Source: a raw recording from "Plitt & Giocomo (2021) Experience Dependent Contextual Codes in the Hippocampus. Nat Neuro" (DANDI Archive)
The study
Head-fixed mice run virtual linear tracks whose appearance is blended between two extremes (morph 0 and 1) while hippocampal CA1 is imaged through an implanted cannula. Rare-morph mice train largely on the extremes; frequent-morph mice see all morphs equally often. The study asks how prior experience shapes CA1 coding of position and context.

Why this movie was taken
It is one excerpt of many sessions collected to compare the groups, not chosen for its content; it may be uneventful. Awake male frequent-morph mouse F3 (CaMKII-cre), two-photon imaging of the CA1 pyramidal layer; GCaMP6f in excitatory neurons (AAV1-CAG-FLEX) brightens as calcium rises. Left: fluorescence. Right: same field, rise above each pixel's clip median divided by local noise; active cells are bright spots, fine speckle is noise. Clip 0-44.95 s, 140 frames, about 0.32 s apart (5 raw frames averaged, 2x2 binned, rigidly aligned, smoothed over neighbouring frames, so fast events are blurred). Scale not recorded; orientation may be rotated or mirrored. Laps: 2.8-13.8 s (morph 0.25), 17.1-30.9 s (0.75), 33.2-44.9 s (0.25). Rewards: 7.2, 26.8, 39.6 s. Licking: 7.1-8.5, 12.2-12.6, 21.2-28.3, 36.6-41.1 s.

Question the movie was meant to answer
Which cells become active, when, and does their activity relate to track position, morph, reward or running?

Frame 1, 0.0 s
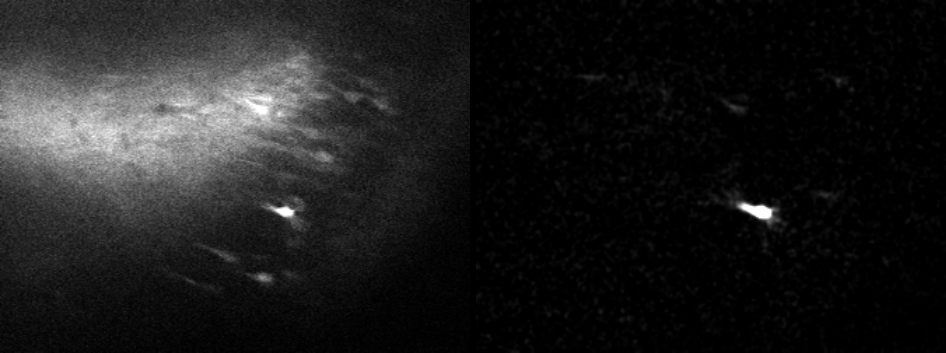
CA1 pyramidal neurons integrate input from CA3 and entorhinal cortex and fire in bursts; spikes open voltage-gated calcium channels, and GCaMP6f reports the resulting calcium rise with a decay of hundreds of milliseconds. In running rodents many of these cells are place cells, each firing along a limited stretch of track, and many change rate or field when the context changes. The laps ahead (morph 0.25, 0.75, 0.25) let us ask whether a cell follows position, morph, reward or running, though three laps can only suggest an answer.

The mouse is between laps and not licking but still runs at about 48 cm/s, and the population is mostly quiet except for one strongly active neuron. Its soma and a thick tapering process, probably a proximal dendrite, stand far above their clip median, with fainter thin branches leaving the opposite side, so calcium is raised beyond the cell body. A strong burst fits. A sharp-wave ripple is an unlikely cause, because ripples belong mainly to sleep, immobility and consummatory behaviour (PMC5263253). A few other cells or processes are only weakly raised. The other visible somata are elongated, with roughly parallel processes running toward a hazy bright region, probably dense labelled neuropil, which suggests the plane cuts the cell layer obliquely. That haze shows little rise, so its brightness reflects baseline fluorescence rather than current firing.

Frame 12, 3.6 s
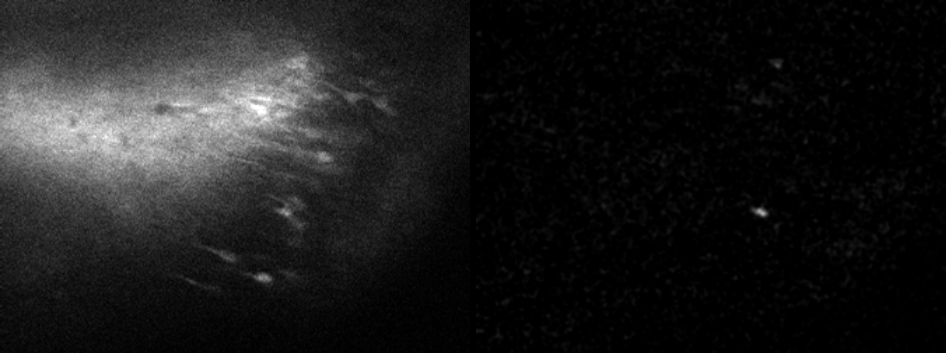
The strongly active neuron is clearing its calcium load, and little new firing replaces it as the first lap (morph 0.25) begins at 2.8 s. Its fine branches and proximal dendrite fade within about 2 s, while the soma stays raised and is only weakly so at 3.6 s. Thin processes have more membrane per volume, so pumps probably empty them faster, although their weaker signal would also reach the noise sooner. A decline over more than 3 s outlasts typical GCaMP6f decay after a few spikes, suggesting a large burst or some continued firing.

Meanwhile, two neighbouring cells at the edge of the bright neuropil are briefly active in sequence: one peaks near 0.6 s, then the other, with a long thin process, near 1.9 s, and both are almost gone by 3.6 s. All three events began before the lap, so they cannot be assigned to this lap's track position or to reward. Crossing into the lap recruits no clear group of cells here.

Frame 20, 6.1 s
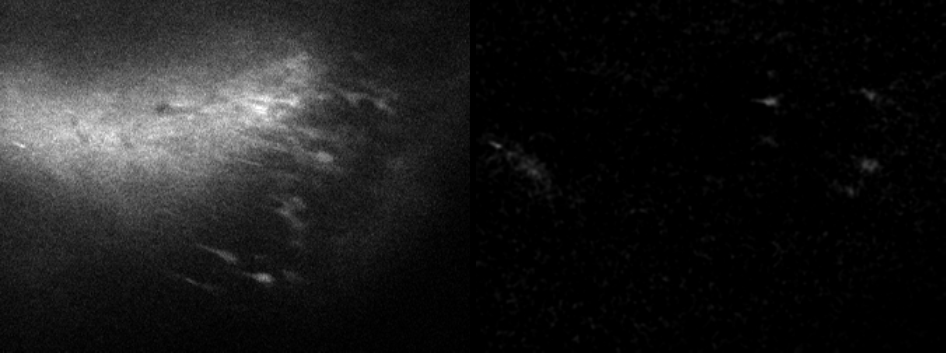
A small group of neurons now becomes active in staggered order as the mouse moves through the first lap. Away from the bright neuropil, calcium rises in two neighbouring cells, first as a faint diffuse patch at 3.9 s. One is strongest near 4.5 s and the other, triangular with short processes, near 4.9-5.2 s; both are waning by 6.1 s. A third cell, at the neuropil edge and with a thin process, switches on by 5.8 s. The initially bursting neuron has meanwhile cleared nearly all its calcium.

Place cells with successive fields would produce such an order, but one pass cannot separate position from elapsed time or running. These events precede licking (7.1 s) and reward (7.2 s), so neither caused them, though anticipation could contribute.

Within the neuropil, a streak and diffuse patch rise by 4.5 s, weaken, then return at 6.1 s. This may be repeated dendritic or out-of-focus cell activity, but running-related focal shifts could mimic it.

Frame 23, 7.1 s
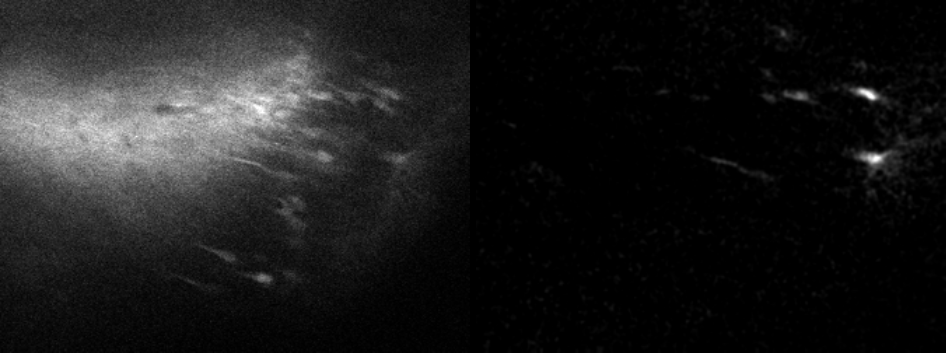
A fresh group of CA1 neurons takes over as the mouse nears reward. One elongated cell far from the neuropil goes from barely raised at 6.1 s to strong by 6.5 s and is still climbing at 7.1 s, which suggests sustained or repeated bursting. Close to the small triangular cell that fired near 5 s, calcium climbs sharply from 6.8 s, but the new signal has its own, shifted outline, so it probably belongs to a second, overlapping triangular neuron rather than to a second burst of the first. Its fine processes fan away from the neuropil at 7.1 s, probably basal dendrites filled with calcium by back-propagating spikes.

Only at 7.1 s do a cell near the neuropil edge and a long thin process without a clear soma join, the latter probably a dendrite of an out-of-plane cell. The neuropil streak and patch fade.

The two strong cells rise before licking and reward, as the mouse passes about 190 cm, so a place field or reward approach could explain them, but reward delivery cannot. The late joiners coincide with lick onset, and smoothing across frames blurs their order.

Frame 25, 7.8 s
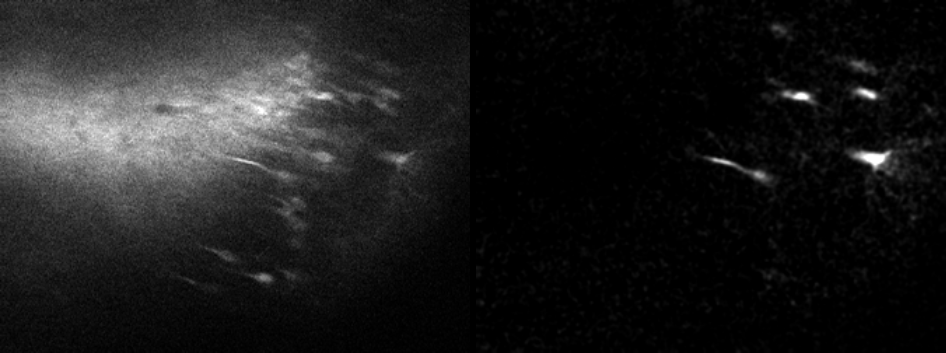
The CA1 ensemble active around reward (7.2 s) grows while the mouse licks, with newer members catching up as an earlier one passes its peak. The cell at the neuropil edge jumps to strong by 7.4 s and holds, and the triangular cell keeps loading calcium through its soma and tapering neuropil-directed process, probably the apical trunk, which points to continued bursting. The elongated cell far from the neuropil is slightly weaker, while a fainter cell beside it is rising.

The thin process, called soma-less earlier, ends in an in-plane soma that emerges by 7.4 s, so it is probably that cell's apical dendrite. Dendrite and soma rise together, each near 40% of its peak at 7.1 s and both highest at 7.8 s. The dendrite stands out first only because it gives the larger absolute signal. Spikes invading the trunk as the soma fires would explain the shared time course, and the movie gives no sign of a leading dendritic event.

Because smoothing blurs onsets around 7.1 s, the newer responses could follow reward, licking or position. Recurrence near 26.8 and 39.6 s would favour a reward-related or place response over chance.

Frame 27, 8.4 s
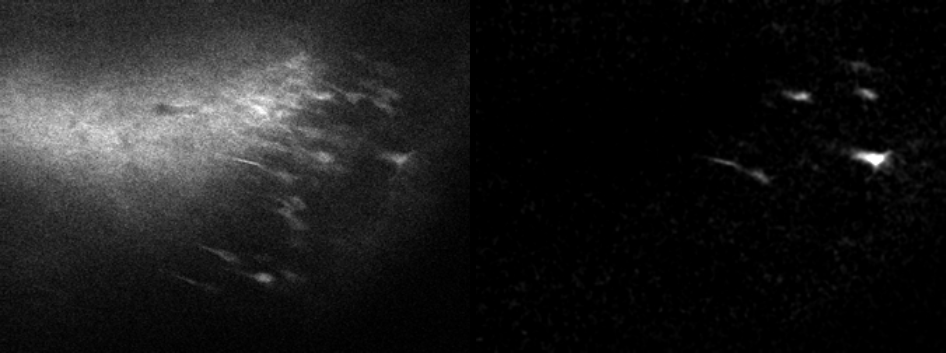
The ensemble active around reward is switching off: most of its neurons are now clearing calcium, and no new cell clearly joins. The cell at the neuropil edge and the elongated cell far from it dim steadily through 8.1 and 8.4 s, a pace expected of GCaMP6f once firing stops or slows sharply, so their main bursts probably ended by about 7.8 s. Licking continues until 8.5 s, so sustained licking alone does not keep these cells firing. A brief response to reward or lick onset, or a place field the mouse has left, still fits.

In the cell with the long apical dendrite, the two compartments rose together but now part: by 8.4 s the dendrite has fallen to about half its peak and the soma to about two thirds. A thin process has more membrane per volume, so faster calcium extrusion there is a likely reason.

The triangular cell remains strong in its soma and proximal trunk while its fine basal processes fade. Its fluorescence peaked near 8.1 s, almost a second after reward, and has only just begun to fall, so it fired longer than its neighbours and probably carries a larger calcium load.

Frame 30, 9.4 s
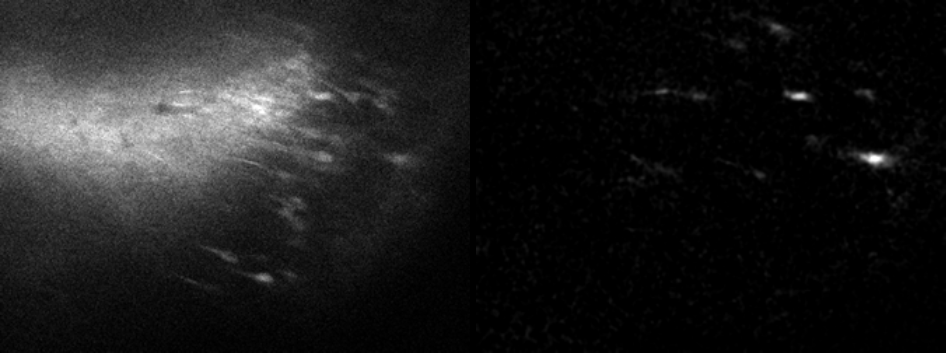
The reward-period CA1 ensemble keeps clearing calcium, except that one member fires again while a few weakly active elements join after licking stops (8.5 s). The cell at the neuropil edge, dimming at 8.4 s, brightens by 8.7 s, holds at 9.1 s and slips slightly by 9.4 s. It probably fired a second bout, now with the mouse no longer licking.

The elongated cell and the cell with the long apical dendrite fade steadily, the dendrite almost to noise. The triangular cell has lost its fine processes but its soma stays strong, as expected of slower somatic clearance or some residual firing.

From 8.7-9.1 s, a cell beyond the neuropil's far margin that was weakly active around 7.4-7.8 s rises again, and a faint patch beside the triangular cell and a thin neuropil process appear, with an oblique streak clearer at 9.4 s. These could be position-related or dendritic activity, but a focal shift as the mouse's movement changes could expose several processes together.

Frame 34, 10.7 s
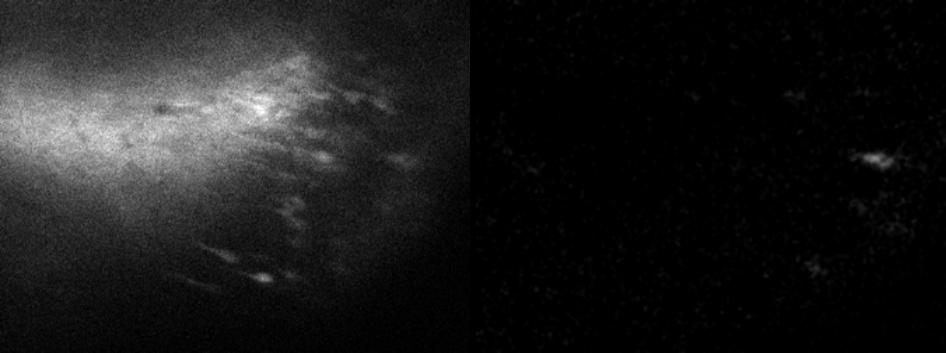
The CA1 ensemble active around reward is nearly silent as the mouse continues the lap without licking, and no strong new group replaces it. The cell at the neuropil edge, which fired a second bout, loses most of its signal by 10.0 s and is barely above noise at 10.7 s, so that bout was probably brief. The oblique streak, and soon afterwards the cell beyond the far neuropil margin, drop to noise. The thin neuropil process lasts until about 10.0 s before fading, so these late elements did not all switch off together, which weakens a single focal shift as the explanation.

The triangular cell now clearly declines yet remains the most active, consistent with a large calcium load or tapering firing. The faint patch against its soma dims less and becomes relatively more prominent, perhaps an overlapping neighbour.

From 10.3 s, diffuse, weak patches emerge below it and farther from the neuropil. They may be out-of-focus cells beginning to fire, but a small focal shift remains possible.

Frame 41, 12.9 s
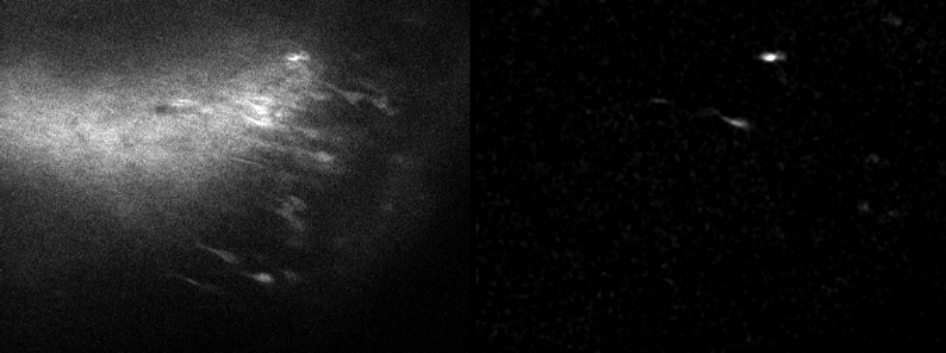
CA1 activity passes to a different set of neurons as the mouse nears the end of the lap (13.8 s). The triangular cell has cleared almost all its calcium. Of the weak patches below it, one sharpens into a compact core with a diffuse surround by 11.3-11.6 s, then fades to a faint remnant; that focal rise favours a firing, partly out-of-focus cell over a focal shift.

At the neuropil, one element rises at 11.3-11.6 s and is nearly gone by 12.3 s, when a neighbouring cell is already strong. This second cell's tapering process runs into the neuropil, probably its apical dendrite, and its soma starts to dim by 12.9 s. A compact cell at the neuropil's tip, faint at 12.3 s, climbs steeply through 12.9 s.

The first element precedes the licks at 12.2-12.6 s, so licking cannot explain it. The tip cell coincides with licking but keeps loading calcium afterwards. Late-track position fits this sequence, but elapsed time or running could too.

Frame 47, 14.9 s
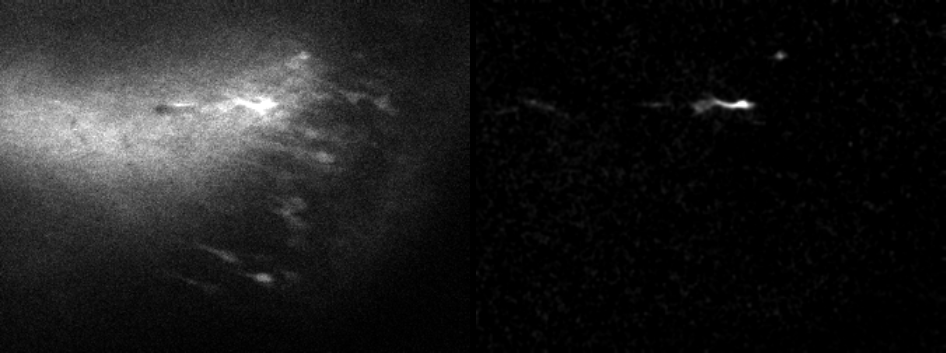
CA1 activity hands over again across the lap's end (13.8 s), from the compact cell at the neuropil's tip to a neuron within the neuropil. The tip cell is strongest around 13.3-13.9 s, then clears most of its calcium by 14.9 s, so its firing probably dropped near the lap boundary. The cell active at 12.3-12.9 s fades almost completely.

A thin neuropil process and a rounded, blurred patch, probably an out-of-focus soma, build to about 14.2 s. The process is nearly gone by 14.9 s while the patch lingers. A nearby cell is hardly visible at 13.9 s but rises by 14.2 s and keeps loading calcium through its soma and winding proximal dendrite. Its later, still-climbing signal suggests that it is separate from the fading process.

This burst grows after the lap, without licking or reward, while the mouse slows to an average of about 21 cm/s. A response to the track's end could explain it; a ripple-associated burst would need a pause that this average could hide. Faint changes elsewhere in the neuropil leave some focal shift possible, though that alone would hardly produce so strong a rise.

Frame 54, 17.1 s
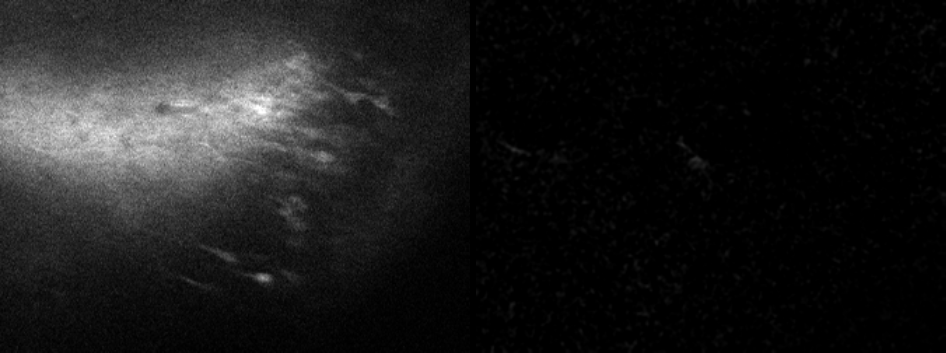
The inter-lap burst ends and CA1 falls nearly silent before the second lap (morph 0.75) starts at 17.1 s. The neuron within the neuropil keeps its soma and winding dendrite strongly loaded through 15.5 s, drops steeply by 16.2 s and is lost in noise by 17.1 s. More than a second of high calcium suggests repeated spiking, longer than one typical ripple. The mouse also keeps moving, at about 21 and then 35 cm/s on average, so ripples are an unlikely source unless it briefly stopped. A response to the lap's end or to the interval between tracks fits better.

A blurred patch against its soma rises only at 15.2-15.5 s and outlasts the bright core, so it is probably an overlapping, partly out-of-focus neighbour. The tip cell finishes clearing by about 15.5 s.

From 16.8 s, a small cell with a thin process toward the neuropil becomes weakly active and strengthens slightly by 17.1 s, when another thin neuropil process also appears. The cell's rise begins just before the lap, so the new track's appearance did not start it.

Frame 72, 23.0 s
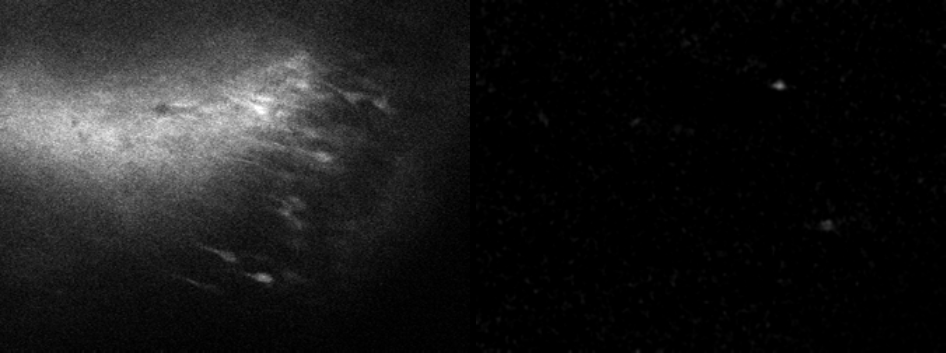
CA1 activity passes through a relay of small neuron groups as the mouse runs into the second lap (morph 0.75). The small cell that began rising just before the lap peaks near 17.8 s and is joined by a compact neighbour at 18.1 s; both are silent by 19.1 s. A cell in the bright neuropil near its tip is then active. By 20.0 s, at about 150 cm, a more strongly loaded neighbour has joined, with an elongated cell far from the neuropil. The neighbour has the same outline as the cell that fired near 0.6 s between laps and weakly near 11.6 s late in lap 1, so one neuron is being reused at quite different places, which a single fixed place field does not explain.

At about 20.7 s a dendrite running into the neuropil outshines its soma, and both fade within a second. It lies apart from lap 1's long-dendrite cell, so this is a different neuron. Its signal precedes licking (21.2 s), so position or approach fits better than licking.

A diffuse, probably out-of-focus cell, faint at 21.0 s, peaks near 22.0 s, and a compact cell near the neuropil tip is active at 22.3-23.0 s. The mouse is licking but unrewarded, so sequential place fields are plausible, though elapsed time remains possible.

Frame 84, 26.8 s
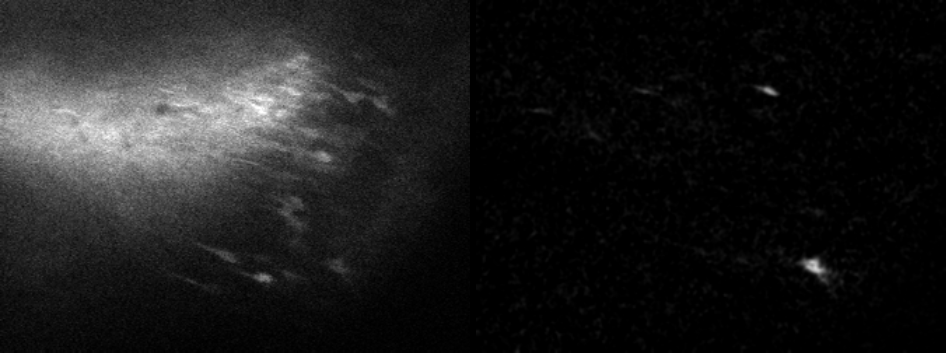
CA1 moves from weak, prolonged activity to a strong burst as reward arrives (26.8 s). The compact cell near the neuropil's tip clears by 23.6 s, while a broad, blurred zone far from the neuropil and a separate patch rise together, peaking near 24.3 s. Most of this blur fades, but an elongated core stays raised until 26.2 s, suggesting continued firing in a partly out-of-focus cell. The shared onset of the blur leaves a focal shift possible.

By 26.2 s an elongated element at the neuropil edge and a faint cell farther away appear; by 26.8 s the latter is strongly loaded, with short processes fanning away from the neuropil. It lies well away from lap 1's triangular cell, so lap 2's strongest reward-time neuron is a different one. It fires at about 320 cm, and a faint patch with the same outline appeared at 10.3-10.7 s in lap 1, near 300 cm and well after that lap's reward. A place response around this stretch at both morphs is therefore possible, though the first event was weak.

Both rises begin before reward, as the mouse slows almost to a stop, favouring position, slowing or anticipation over reward delivery. Licking throughout shows that licking alone does not drive this burst. Weak neuropil streaks at 26.8 s could reflect movement.

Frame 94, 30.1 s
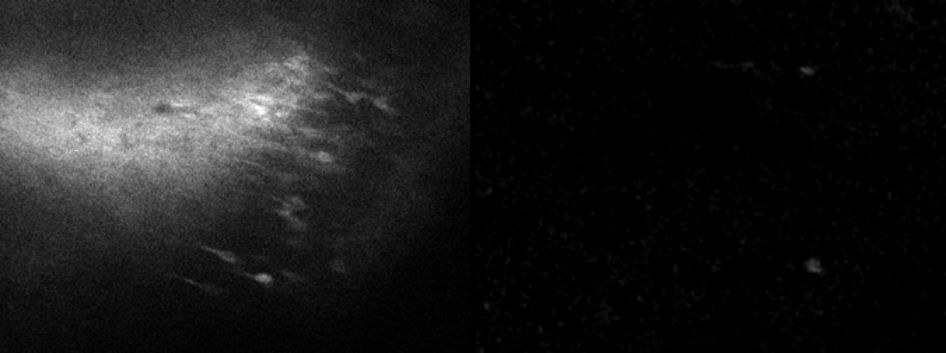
The reward-period response narrows to one neuron, which fires hard, holds its calcium high and then clears it. The distant cell peaks near 27.5 s, just after reward, slips slightly by 28.1 s, then holds level until about 28.8 s before falling to a faint soma at 30.1 s. The pause in its decline suggests further spikes after reward, as licking ends (28.3 s) and the mouse runs on. Lap 1's reward-time neurons stay silent, so the strong response around reward is not the same in the two laps; the different morph, the different reward location (340 against 244 cm) or trial-to-trial variability could explain that.

The neuropil-edge element drops by 27.5 s and weakly recovers at 28.5 s, probably a few extra spikes. Several parallel neuropil processes rise at 28.5-29.1 s and are gone by 30.1 s. They follow the end of licking, as similar streaks did in lap 1, so dendritic firing or a movement-related focal shift fits.

A compact cell just beyond the neuropil's tip peaks near 29.4-29.8 s, shortly before lap end at about 400 cm. It is not the tip cell that was active late in lap 1, so late-track activity falls to different neurons on the two laps.

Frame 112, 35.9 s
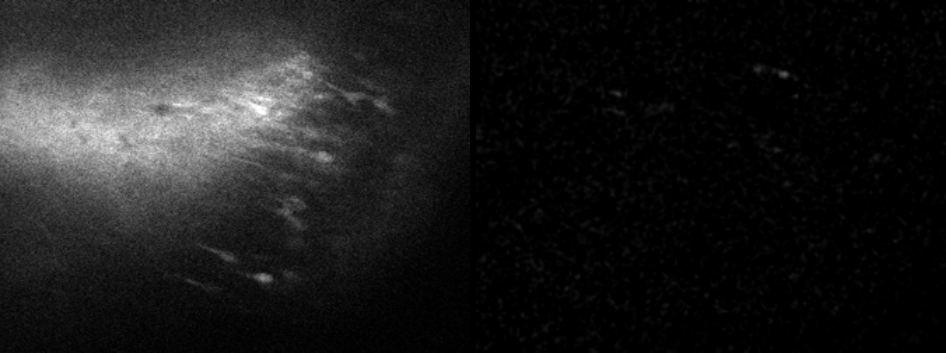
CA1 drops into a lull across the lap boundary (30.9 s), broken by brief events, and firing restarts sparsely in the third lap (morph 0.25, from 33.2 s). The distant cell of lap 2 is almost cleared by 31.0 s. A short process deep in the neuropil is active then, and by 32.0 s two roughly parallel processes, one with a thicker, probably somatic segment, have replaced it. Everything is near noise at 33.0 s, so this inter-lap activity is shorter than the burst after lap 1. The mouse is running at about 35-50 cm/s, which makes a ripple unlikely; brief firing or a small focal shift is possible.

Lap entry recruits no clear cells by 34.0 s. By 34.9 s a compact cell at the neuropil edge is strongly loaded, with a faint patch farther out near the sites of lap 1's two triangular cells but too weak to match; both are lost by 35.9 s, suggesting a short burst. A weak elongated pair near the neuropil's tip peaks near 35.6 s. These precede licking (36.6 s), so position or running fits better.

Lap 1's early cells, active at about 80-120 cm, do not reappear although the mouse crosses the same stretch of the same morph at 34.7-35.3 s. A fixed place field for them is therefore not supported by this pass.

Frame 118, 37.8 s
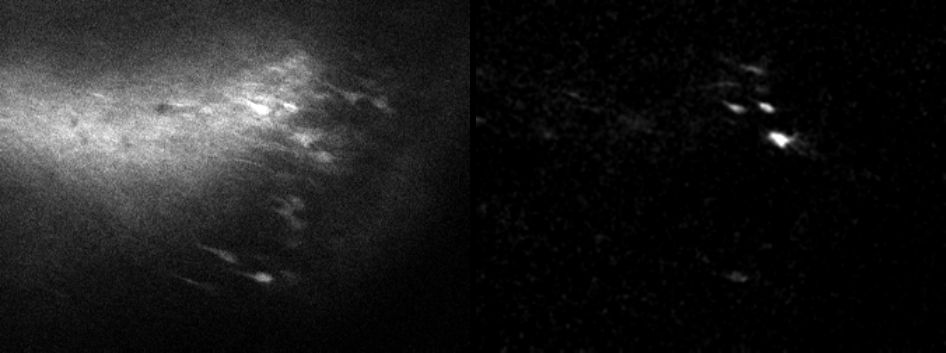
CA1 leaves its near-silence and recruits a staggered group of neurons as the mouse begins licking (36.6 s), still well before reward (39.6 s). The weak pair near the neuropil's tip fades by 36.2 s. A cell within the neuropil then appears at 36.5 s and loads its soma and tapering process, probably the apical trunk, through 36.9-37.2 s before dimming. This is the neuron already seen near 0.6, 11.6 and 20.0-20.4 s. It is therefore active on all three laps, but near 350, 150-160 and now 190-220 cm, and once between laps. A neighbour at the neuropil edge starts weakly, holds until 37.2 s, then climbs steeply. By 37.8 s its fine processes fan away from the neuropil, probably basal dendrites, suggesting stronger or repeated bursting. A compact cell between them joins only at 37.5-37.8 s.

Reward cannot have caused these rises. The first coincides with lick onset within the smoothing blur, but its decline during continued licking, its earlier firing without licking and the later joiners argue against one shared lick response. A single stable place field does not fit the recurring cell either; fields or anticipation could still explain the others. Faint tip processes and a weak cell far from the neuropil at 37.8 s could be new firing or a slight focal shift.

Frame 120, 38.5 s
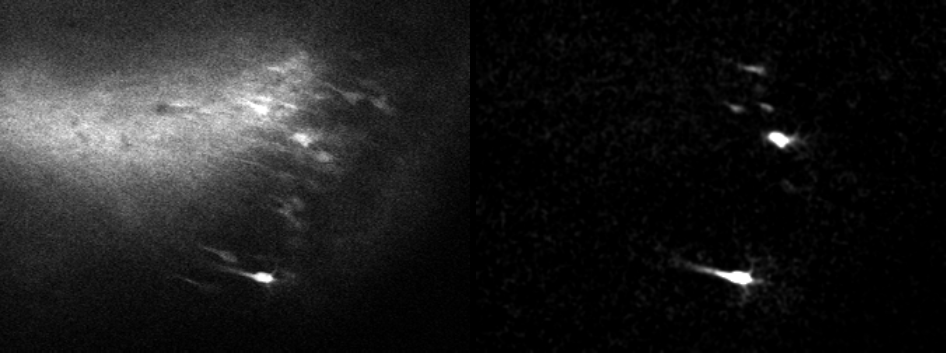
A CA1 neuron far from the neuropil begins an intense burst as the mouse licks, more than a second before reward. Barely raised at 37.8 s, it loads its soma and neuropil-directed proximal dendrite by 38.2 s. By 38.5 s calcium is evident farther along that dendrite and in short processes opposite, probably basal dendrites, as expected if repeated spikes back-propagate. This settles the earlier ambiguity about the weak far cell: it was starting to fire, not drifting into focus.

It is not the triangular cell of lap 1 or the strong reward-time cell of lap 2, which lie elsewhere and stay quiet now. It is instead the elongated far cell that fired briefly near 20.4 s in lap 2, at about 160 cm; here it fires from about 250 cm, as the mouse slows to roughly 8 cm/s. It stayed silent through lap 1 even though the morph was the same. One burst before reward thus shows no repeatable tuning, though anticipation, slowing or a place response on this lap remains possible.

Meanwhile, the neuropil-edge cell stays strongly loaded, suggesting continued firing, while the compact cell between it and its earlier neighbour dims by 38.5 s. The persistent tip process probably reflects real activity too.

